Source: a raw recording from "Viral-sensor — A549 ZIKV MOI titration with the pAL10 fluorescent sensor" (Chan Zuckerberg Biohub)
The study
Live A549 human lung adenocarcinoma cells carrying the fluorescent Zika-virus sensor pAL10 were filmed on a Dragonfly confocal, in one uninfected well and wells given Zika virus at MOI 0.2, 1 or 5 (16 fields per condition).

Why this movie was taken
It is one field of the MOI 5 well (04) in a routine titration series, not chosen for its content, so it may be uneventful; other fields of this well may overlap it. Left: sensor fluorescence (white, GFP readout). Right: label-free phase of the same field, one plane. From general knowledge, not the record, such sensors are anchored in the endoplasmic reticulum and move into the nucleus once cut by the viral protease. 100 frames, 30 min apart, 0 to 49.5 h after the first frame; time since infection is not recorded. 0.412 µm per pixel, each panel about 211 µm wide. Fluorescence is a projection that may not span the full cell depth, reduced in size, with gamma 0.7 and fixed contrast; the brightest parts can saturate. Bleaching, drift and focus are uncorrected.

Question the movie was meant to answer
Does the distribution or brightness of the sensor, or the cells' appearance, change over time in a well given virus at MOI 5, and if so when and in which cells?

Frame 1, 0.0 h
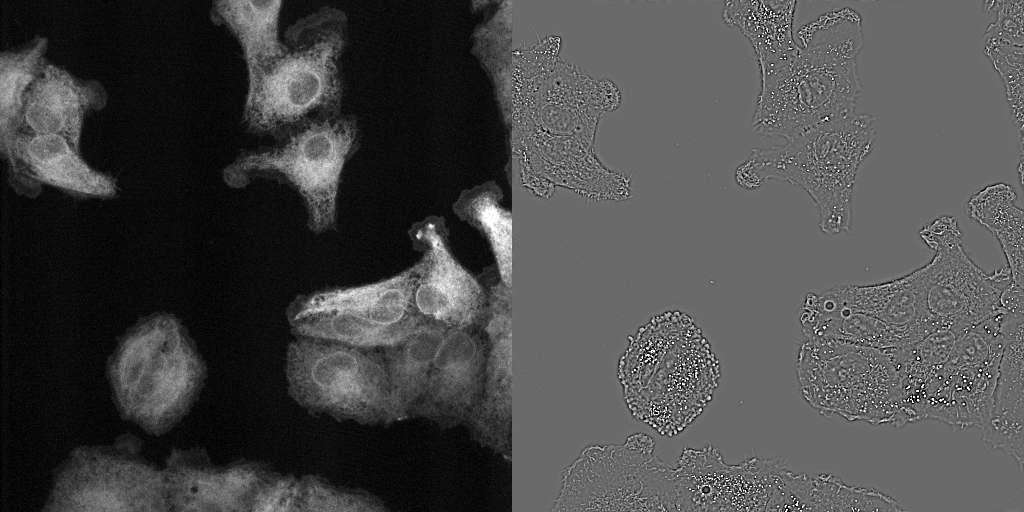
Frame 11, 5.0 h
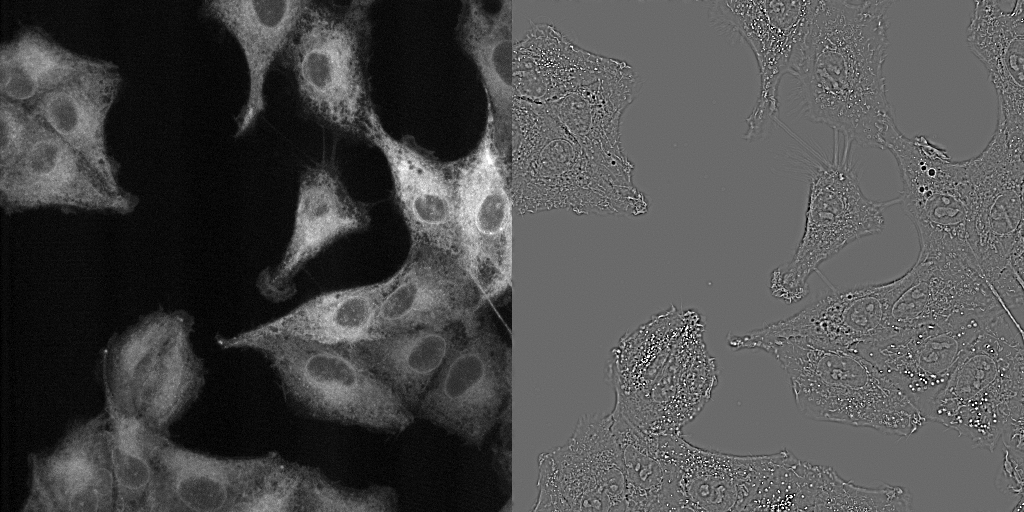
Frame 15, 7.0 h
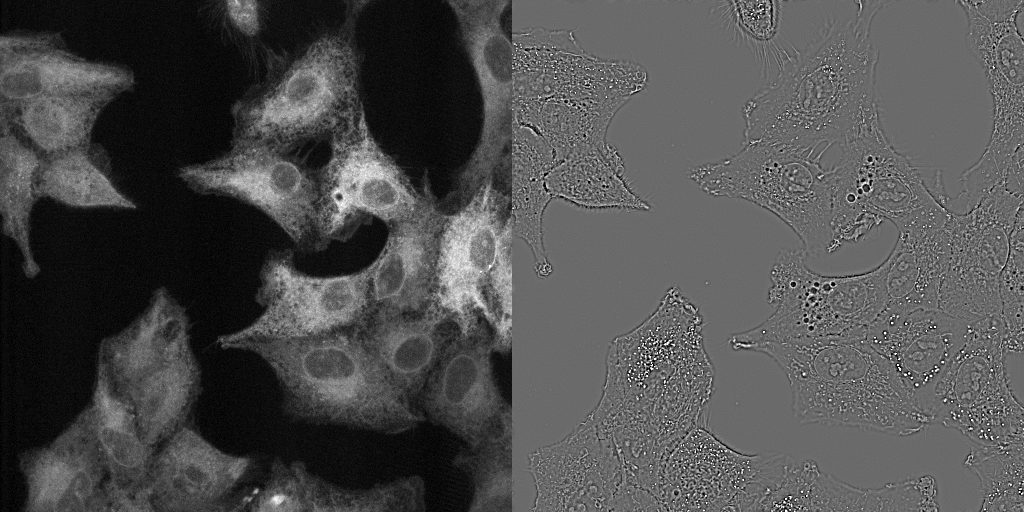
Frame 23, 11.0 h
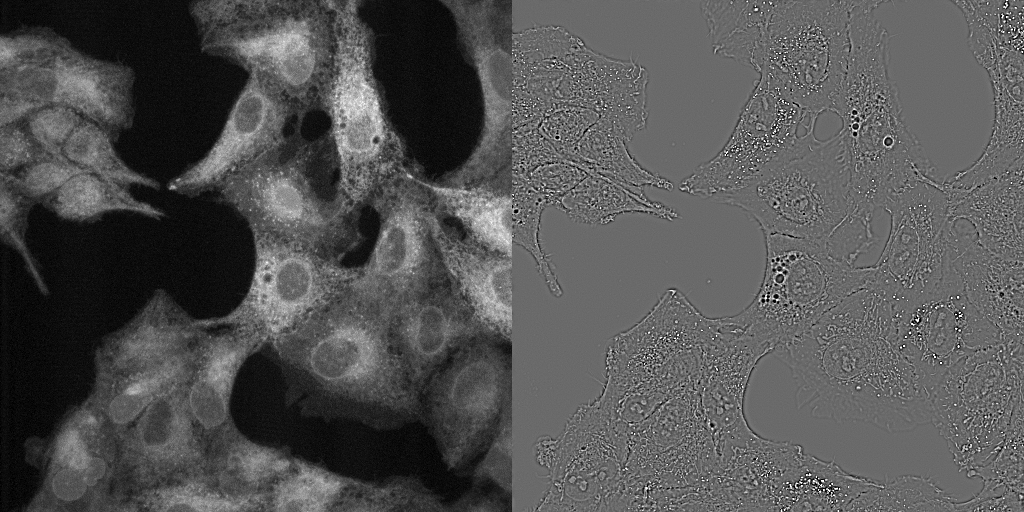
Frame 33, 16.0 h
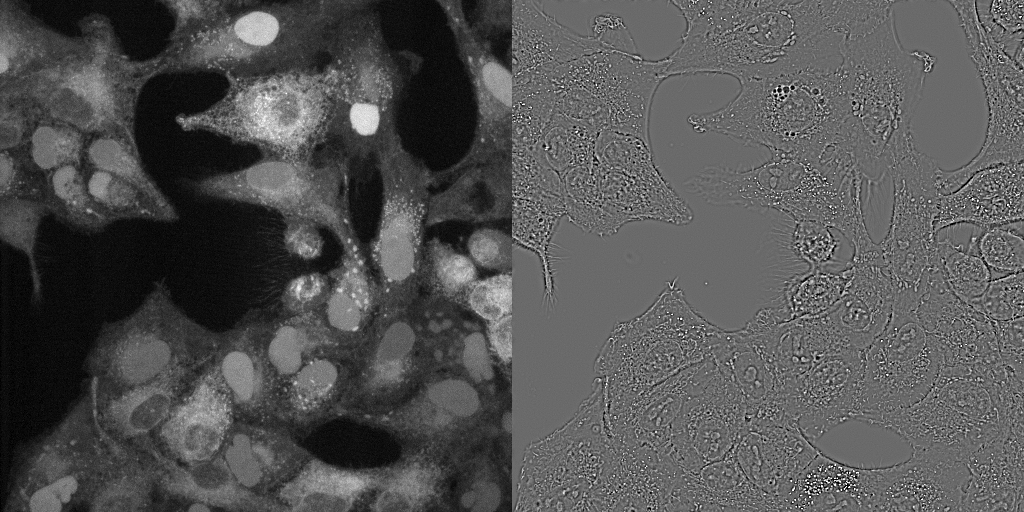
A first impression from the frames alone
Holdouts span bright and dim sensor expression and may belong to a few lineages. Seen: both the brightest ER cells and a very dim cell with a large rimmed nucleus stay uncut to the end. The vesicle-bearing mother divides at about 17.5-18 h into two uncut daughters, and upper-left and low-field uncut cells also leave uncut daughters. The holdouts touch converted cells for many hours. Inference: sensor level alone is unlikely to explain non-conversion, because dim cells offer less substrate and should empty readily. A heritable or long-lived state, such as entry defect, interferon response, abortive infection or a sensor variant, would make holdouts clonal. Random escape from infection is less natural at nominal MOI 5, but effective MOI and later spread are unknown.

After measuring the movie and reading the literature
Daughters of uncut cells start uncut; some convert
In one field of a dish given Zika virus, all three spared cells followed through division had two daughters that were also spared at first, but three pairs of sisters that turned positive matched just as well and at least nine long-spared cells in three other fields turned positive late, so the movie does not show an inherited resistance.

The test that the lineage idea needs, sisters against unrelated neighbours with brightness controlled, could not be run: there are too few complete families, no stain, and no recorded time of virus addition.

What is seen: cells that keep the sensor uncut to the end are real. At frame 100, 6 of 6 sampled uncut nuclei have ratios of 0.67-1.25, against 7.4-15 in 8 of 8 converted cells. Uncut cells range about 2.7-fold in brightness at frame 60, and three holdout ancestors at 11 h lie within the range of thirteen cells judged converters, six of them followed only in coarse views. Sensor amount alone is a poor explanation.

The family tree needed correction. The vesicle-bearing mother has two uncut daughters, but the bright pair at the end is one daughter plus a separate granular cell from the right; the true sister leaves uncut near frame 75. Two more uncut cells also give two uncut daughters, checked only to about frame 42.

Matching sisters are not special to holdouts. Three other pairs, two in the upper-left colony, both convert. That is 3 uncut pairs, 3 converting pairs and 0 of 6 discordant. Inheriting the mother's infection, or its absence, explains this as well as inherited susceptibility.

Being uncut is not always permanent. In three other fields at least nine long-uncut cells convert late, including two sisters about 5 h apart. I did not count how many could have converted. In the main field none was noticed, so some protection such as interferon remains possible but untested.

Against my reading: several uncut cells in field 000001 have indented nuclei, as converted cells often do, and one indented sister converted hours later. Measured solidity was lower in uncut than converted nuclei at frame 60, although outlines leaked. Some uncut cells may therefore already be infected.

Projection and display: gamma and saturation affect the size of the ratios, but cannot create cut and uncut cells side by side in one frame. A projection can lay cytoplasm over a nucleus and raise uncut ratios, and overlap with 30-minute gaps could cause a wrong sister link, especially in the coarse views.

No paper comes with the record. PMC5850402 already reports a plateau and surviving untranslocated A549 cells; PMC11542551 reports long-lived susceptibility states for adenovirus. Only the small sister tally is left as new. Most likely, holdouts are cells missed by or protected from the first wave, with daughters starting in the same status.

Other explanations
Mechanisms can coexist; percentages overlap. (a) Interferon-type bystander protection contributes (about 40%). For: long sparing beside converted cells; an abstract reports >100-fold IFN-I restriction of ZIKV in A549 (PMC7290589). Against/untested: no readout; late conversions occur. (b) Pre-existing heritable low-susceptibility state as main cause (about 15%). For: 3 of 3 holdout pairs match; such memory is published for adenovirus in A549 (PMC11542551). Against: 3 of 3 converting pairs match too; one uncut cell sits within a converting colony (clonality unproven); late conversions. (c) Infected but uncut: faulty sensor or slow/low protease (about 15%). For: indented nuclei in some uncut cells; cells with diffuse sensor from frame 1 in 002001; solidity gives no support to smoother holdout nuclei. Against: holdouts divide, but one converted-looking cell in the main field also appeared to enter division, so division does not prove absence of infection. (d) Sensor level alone (<5%): ranges overlap. (e) Projection, gamma or saturation (<3% for the cut/uncut difference): see full report.

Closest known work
Nearest: PMC5850402 (opened in passages). Same: A549 with an ER-tethered NLS-GFP Zika sensor, live imaging, MOI 10; nuclear-GFP fraction rises within 28 h then plateaus; cells without translocation typically survive (<10% dead against about 80%). So uncut survivors are known. Differs: another construct, clonal reporter lines; no sister analysis in the passages read. Left as new: only the small sister tally (6 pairs) and one pair with staggered late conversion. PMC11542551 (opened in passages): A549 clones keep differing adenovirus susceptibility for 9 weeks; same idea and cell type, different virus, fluctuation test rather than sister time-lapse. Abstracts only: PMC7290589 and PMC7349056 (interferon and RIG-I in ZIKV-infected A549), PMC9640912 (protease-cut dengue reporter), PMC9682998 (interferon from RSV-infected A549 against influenza).

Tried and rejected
Automated count of converted nuclei: shows when the rise occurs, but misses saturated or clumped nuclei and gives 0-6 false positives per frame in the uninfected field, so not used for fractions. Nuclear solidity: came out opposite to the expected direction at frame 60, with leaking outlines; no conclusion. Sister-versus-neighbour test: too few complete pairs. Deaths in holdouts and converted cells were not counted. The origin of the dim large-nucleus cell was not reconstructed; it is dim and uncut at frames 64-79, but its outline at frame 100 was poor.

